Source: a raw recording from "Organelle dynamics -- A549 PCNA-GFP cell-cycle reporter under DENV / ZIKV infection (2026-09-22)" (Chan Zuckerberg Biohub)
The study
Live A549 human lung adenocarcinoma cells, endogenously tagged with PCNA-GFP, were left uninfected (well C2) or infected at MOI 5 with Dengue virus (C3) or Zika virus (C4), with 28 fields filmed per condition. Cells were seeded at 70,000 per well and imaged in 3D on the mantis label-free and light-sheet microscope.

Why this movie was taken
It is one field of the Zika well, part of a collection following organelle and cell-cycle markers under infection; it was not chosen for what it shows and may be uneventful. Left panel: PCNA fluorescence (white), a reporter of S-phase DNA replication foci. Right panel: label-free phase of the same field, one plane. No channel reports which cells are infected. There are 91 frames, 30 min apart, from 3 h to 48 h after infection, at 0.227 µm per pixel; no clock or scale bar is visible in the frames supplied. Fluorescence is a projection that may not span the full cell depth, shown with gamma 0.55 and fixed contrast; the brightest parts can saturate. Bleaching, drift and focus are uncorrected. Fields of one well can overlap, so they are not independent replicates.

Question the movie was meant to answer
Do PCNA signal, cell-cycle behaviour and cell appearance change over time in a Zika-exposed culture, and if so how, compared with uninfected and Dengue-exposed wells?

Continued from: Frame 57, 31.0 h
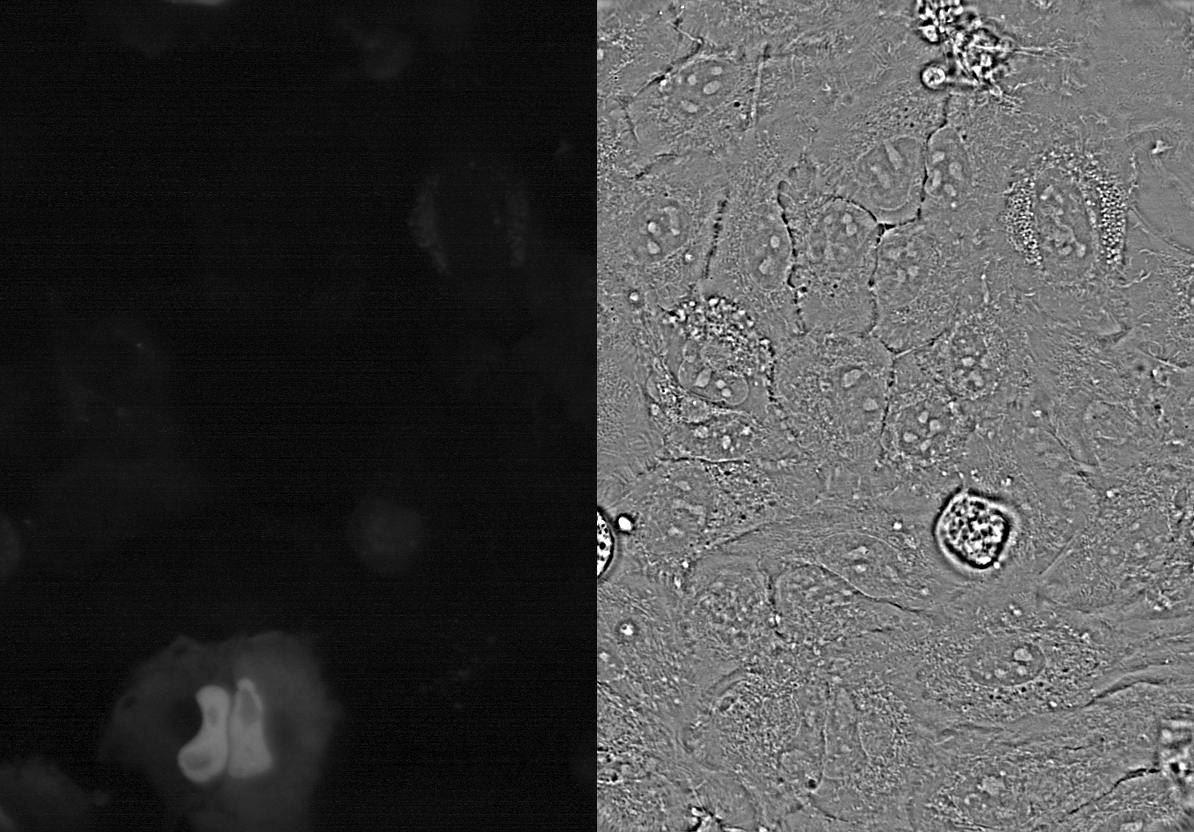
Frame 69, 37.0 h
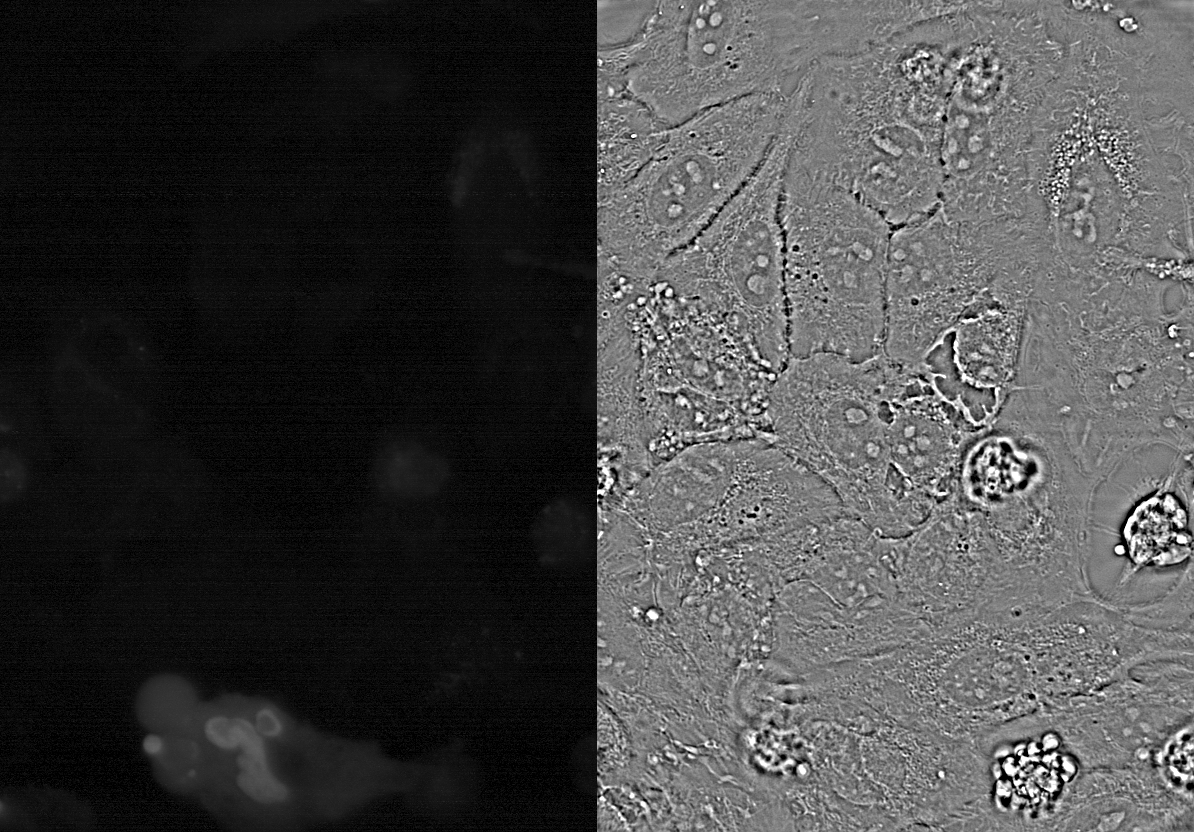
Death spreads and reaches the lower-left pair. These two are not sisters: one has been in view since 3 h, and the other was born at 11.5 h from the second replicating cell. Both stay focus-free, with nuclei still bent around rounded, PCNA-poor or diffuse cytoplasm. By 33.0 h the older nucleus has condensed into bright PCNA-containing fragments and its cell body has shrunk and granulated, the pattern of apoptotic karyorrhexis. The younger cell persists, but its nucleus hooks at one end and by 35.0 h has shed a ring-shaped lobe. A large, dim PCNA-filled bleb adjoins the pair by 35.5 h. Zika replication vesicles do cluster beside the nucleus in A549 cells (PMC13288479), so infection could lie behind the bending, but it is unmarked here.

Division has not stopped: a dim central cell is round on retraction fibres at 32.5 h, and its two blebbing daughters at 33.0 h are flat by 34.0 h.

A cell at the lower right draws in its edges from 33.0 h, opens gaps around itself, and is a heavily blebbed body by 36.0 h; others appear at the right edge. The two sisters born in the centre at 29.5 h pull in jagged edges in turn, from 35.5 and 36.5 h, opening similar gaps. Failing adhesion can thus precede collapse by hours. The formerly tailed cell survives, its vesicle crescents merging into a cap at one nuclear pole. No replication foci remain visible, but few bright cells are left to report them.

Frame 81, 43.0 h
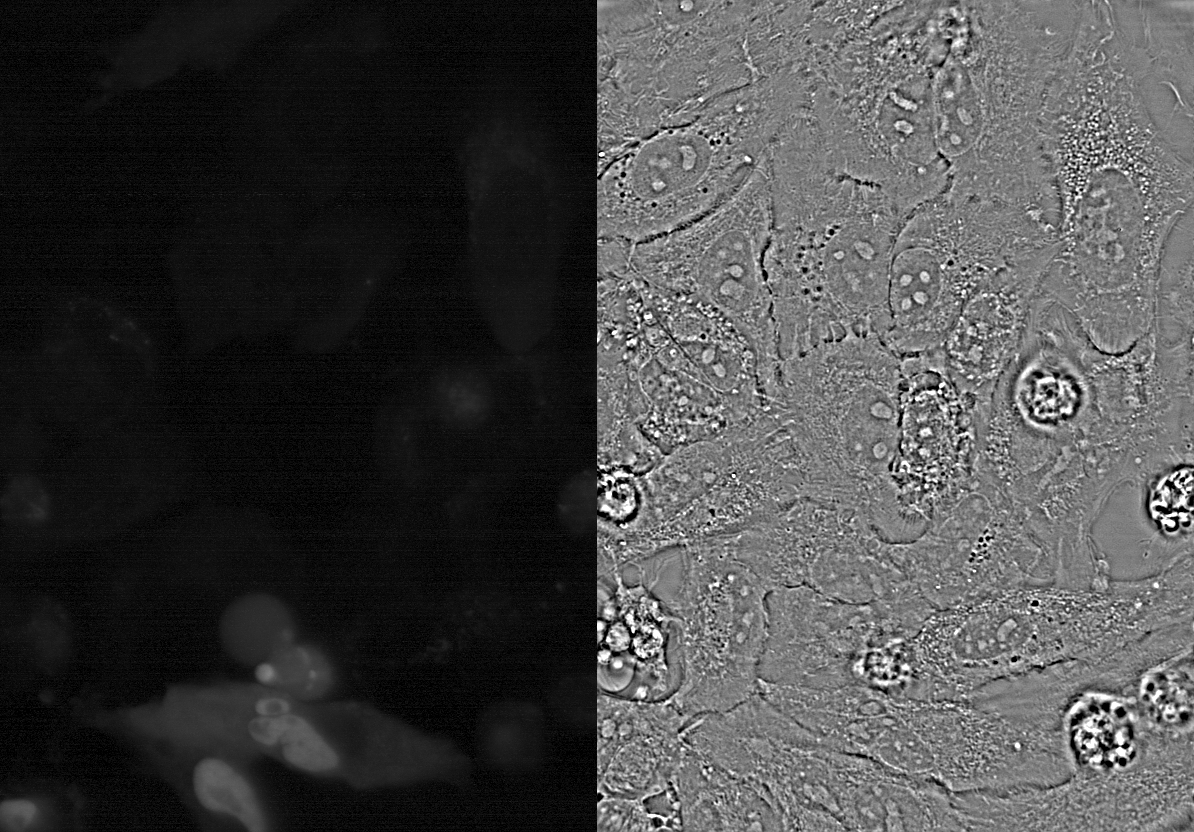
The culture keeps losing cells, but the surviving PCNA-bright cell at the lower left stays intact and spread. Its dead neighbour separates from it from 39.0 h, taking along the dim swollen bleb and condensed, PCNA-bright fragments. That bleb therefore probably belongs to the dead cell, where weakened cortex let cytosol balloon outward. The survivor, now more than 30 h old, keeps smooth PCNA in a lobed nucleus, a separate ring-shaped body (a shed nuclear lobe or micronucleus) and the cytoplasm. It shows no foci, and none were seen since its birth, so it has probably left the cycle or is held in a long G1. A second bright, smooth, notched nucleus moves into view from 40.0 h, also without foci.

At the left edge, a heavily blebbed cell appears by 38.5 h and later swells into large vesicles, probably late apoptosis with failing membranes. The two central sisters diverge for now: the lower one contracts into a dark-edged granular body by 43.0 h, while the gaps around the upper one close. The vesicle-capped cell instead spreads and its nucleus enlarges, so those vesicles have not heralded death. I see no clear division, and infection remains unmarked.

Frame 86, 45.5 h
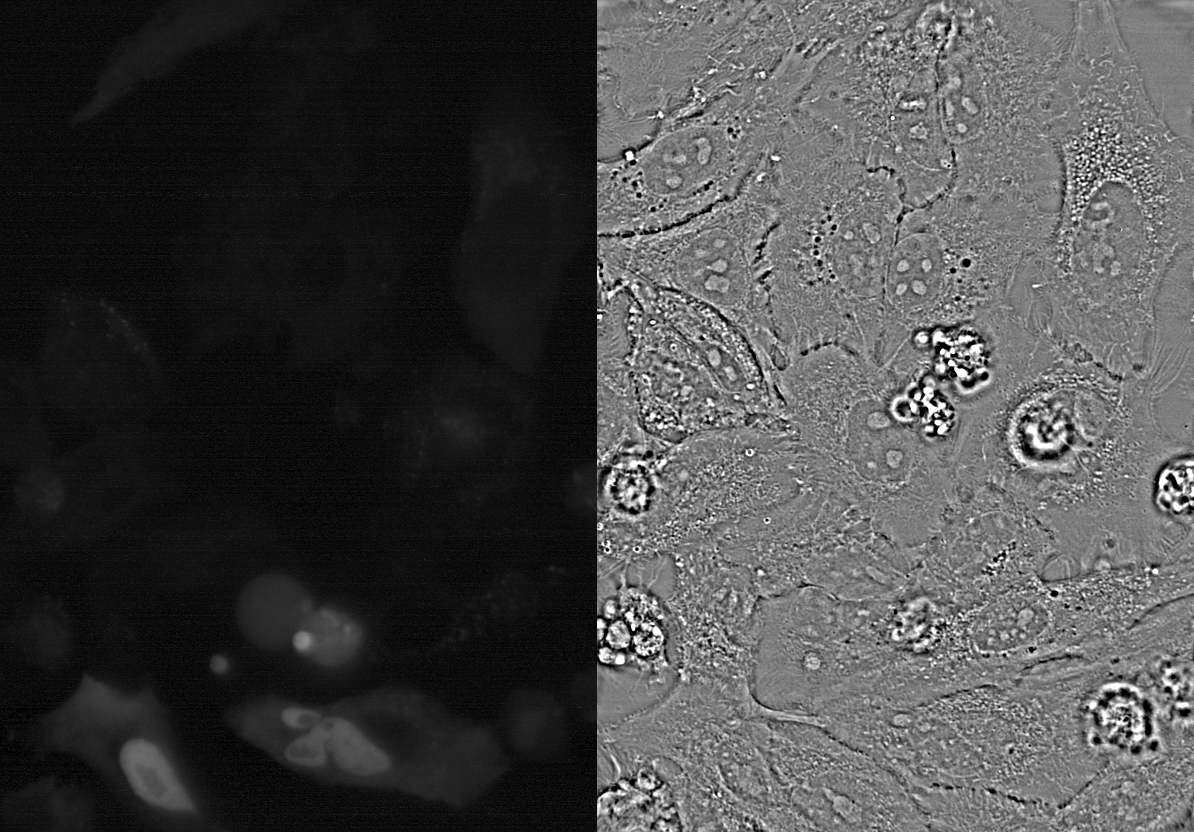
The two central sisters born at 29.5 h die in sequence. The lower one completes its collapse by 43.5 h, becoming a compact blebbed body. The upper one, which had closed the gaps around it, stays flat until 44.5 h, rounds into a spiky body on retraction fibres by 45.0 h, and is a blebbed cluster by 45.5 h. This suggests apoptosis with rapid actomyosin contraction; mitotic rounding is less likely, since no plate or respreading daughters appear. Both retracted and died within about 2 h of each other, 14 to 16 h after birth. Sister cells often share their fate, independently of proximity, in other cells (PMC6299096), so a state or infection inherited from the mother is a likely common cause, though one death prompting the other remains possible. A granular cell at the left now has a similarly thick, dark edge, so it may be retracting too.

The two PCNA-bright cells at the lower left draw apart by 45.0 h, so some of the cytoplasm seen around the survivor was its neighbour's. Both nuclei lack foci, and the survivor's ring-shaped body elongates beside its lobed nucleus. A detached PCNA-positive sphere near them from 44.5 h is probably an apoptotic fragment. The vesicle-capped cell stays spread. Infection remains unmarked.

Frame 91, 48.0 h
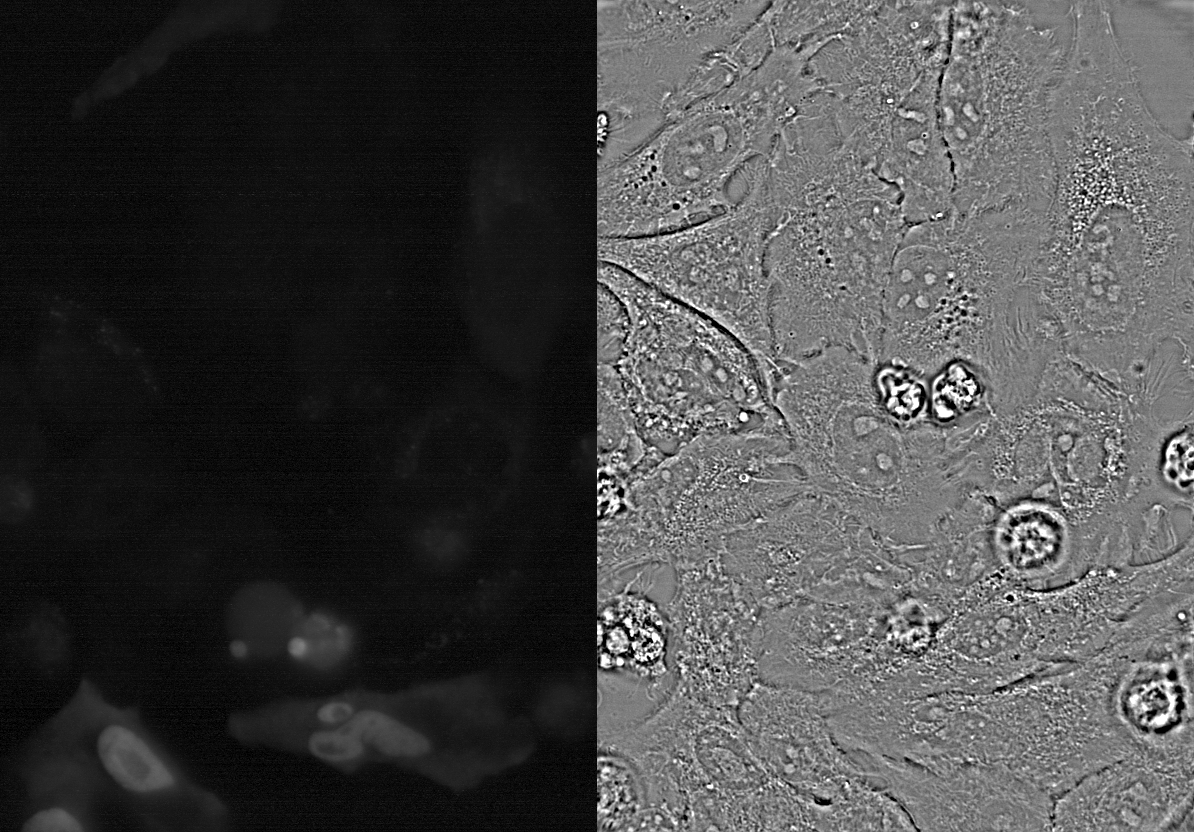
Death adds no clear new victim over the last 2.5 h, and most of the sheet survives to 48 h. The two central corpses draw in their blebs and condense into compact bodies, as late apoptotic cells do. The granular left cell keeps its spread shape and nucleoli, so its thick edge did not predict collapse. A rounded body slides off a flat cell on the right, uncovering an intact nucleus. That body is the corpse of the cell that died at 27.5 h, so dead cells here stay uncleared for 20 h or more while living neighbours spread beneath them; counting bodies therefore adds up past deaths rather than measuring the current rate. Between the two bright cells, a dim one contracts at 46.5 h and soon respreads; rapid mitosis or transient retraction would fit.

The PCNA-bright survivors remain focus-free, one with a lobed nucleus and ring-shaped body. The vesicle-capped cell persists.

Overall, replication continued through the first day and beyond, division until about 33 h, and death rose from about 24 h. Loss of visible S phase rests on few bright cells. Attributing any of these changes to Zika requires the uninfected and Dengue wells.

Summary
PCNA clamps load at replication forks, so its foci mark S phase, and it spreads evenly through the nucleus once forks finish. Zika copies its RNA in the cytoplasm, so any effect on this cycle would be indirect. Early on, A549 cells cycled normally. One cell finished S phase by 5.5 h and another by 10.0 h; both divided after a G2 of only 1 to 1.5 h, and their daughters regained nuclear PCNA within a few hours. A third replicated from about 3.5 to 18.0 h, then stayed in G2 for over 2 h before its nucleus left view. A daughter born at 7.5 h re-entered S at 13.5 h, while its sister stayed focus-free. Dim-PCNA cells kept dividing to about 33 h. A cell that blebbed from 3 h to about 15 h respread, migrated and died only at 30.5 h. From 24 h cells died repeatedly, by blebbing, contraction and condensation. One bright lower-left cell developed a PCNA-poor zone beside its bent nucleus by 22.5 h and died with nuclear fragmentation by 33.0 h. Two sisters born at 29.5 h both retracted and then died at 43.5 and 45.5 h. Much of the sheet was still flat and nucleolated at 48.0 h, but the few remaining bright nuclei lacked foci.

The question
This movie answers partly. Within this field all three features change. PCNA foci are plain at 3.0, 9.0 and 16.0 h and last until a replicating cell leaves view at 30.5 h, but none are seen from 31.0 to 48.0 h; no clear division follows 33 h; and the single blebbed body of 3.0 h, which proved reversible, gives way to several condensed corpses at 48.0 h. Death is the firmest change, although corpses persist for 20 h or more, so their number is cumulative. Loss of S phase is weak evidence here, because few cells are bright and replicating cells drifted out of view. The early frames do argue against an immediate block to replication or mitosis across the culture. A limited comparison points the same way: in a second Zika field about ten bright nuclei showed no clear foci at 38 to 47.5 h and bodies were numerous, whereas an uninfected field still had focal nuclei at 47.5 h and few corpses, so bleaching alone is unlikely to explain the loss. The comparison covers single fields sampled every 5 h, Dengue was not compared by eye, and infection is unmarked, so nothing can be assigned to Zika in individual cells.

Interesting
1. Cell-cycle timing varied widely. One S phase took about 14 h and a daughter's at least 16 h, while sisters diverged in S entry. The timings are well supported, but the cause is unknown: replication stress, light exposure, inherited regulators or infection could each act. Tracking many lineages across all wells, then staining γH2AX, p21 and viral antigen, would separate these.

2. Two bright, unrelated nuclei bent around rounded, PCNA-poor or diffuse cytoplasm, the first by 22.5 h and both by 31.0 h. One cell died by 33.0 h; the other survived with a lobed nucleus and a shed ring-shaped lobe. Zika replication vesicles cluster beside the nucleus in A549 cells (PMC13288479), and such a compartment could indent it; but lobed nuclei also occurred in an uninfected field, so faulty mitosis or crowding could do it too. I am sure of the shape, not the cause. Staining dsRNA or NS3, ER and lamin would test it.

3. Blebbing was not always death, and death ran in a family. One cell blebbed for about 12 h and recovered, while two sisters retracted and died about 2 h apart, 14 to 16 h after birth. Shared inherited state or infection of the mother would explain the pair; a single pair cannot show it. Lineage tracking with a live caspase reporter and a viral reporter would.

4. A central cell lost its tail, gathered perinuclear vesicles with extranuclear puncta, and survived to 48.0 h. The puncta were present at 3.0 h, in this and other dim cells, which favours lysosomes or lipofuscin over viral membranes; identity remains a guess. LysoTracker, BODIPY and viral staining, with untagged cells to check autofluorescence, would distinguish them.

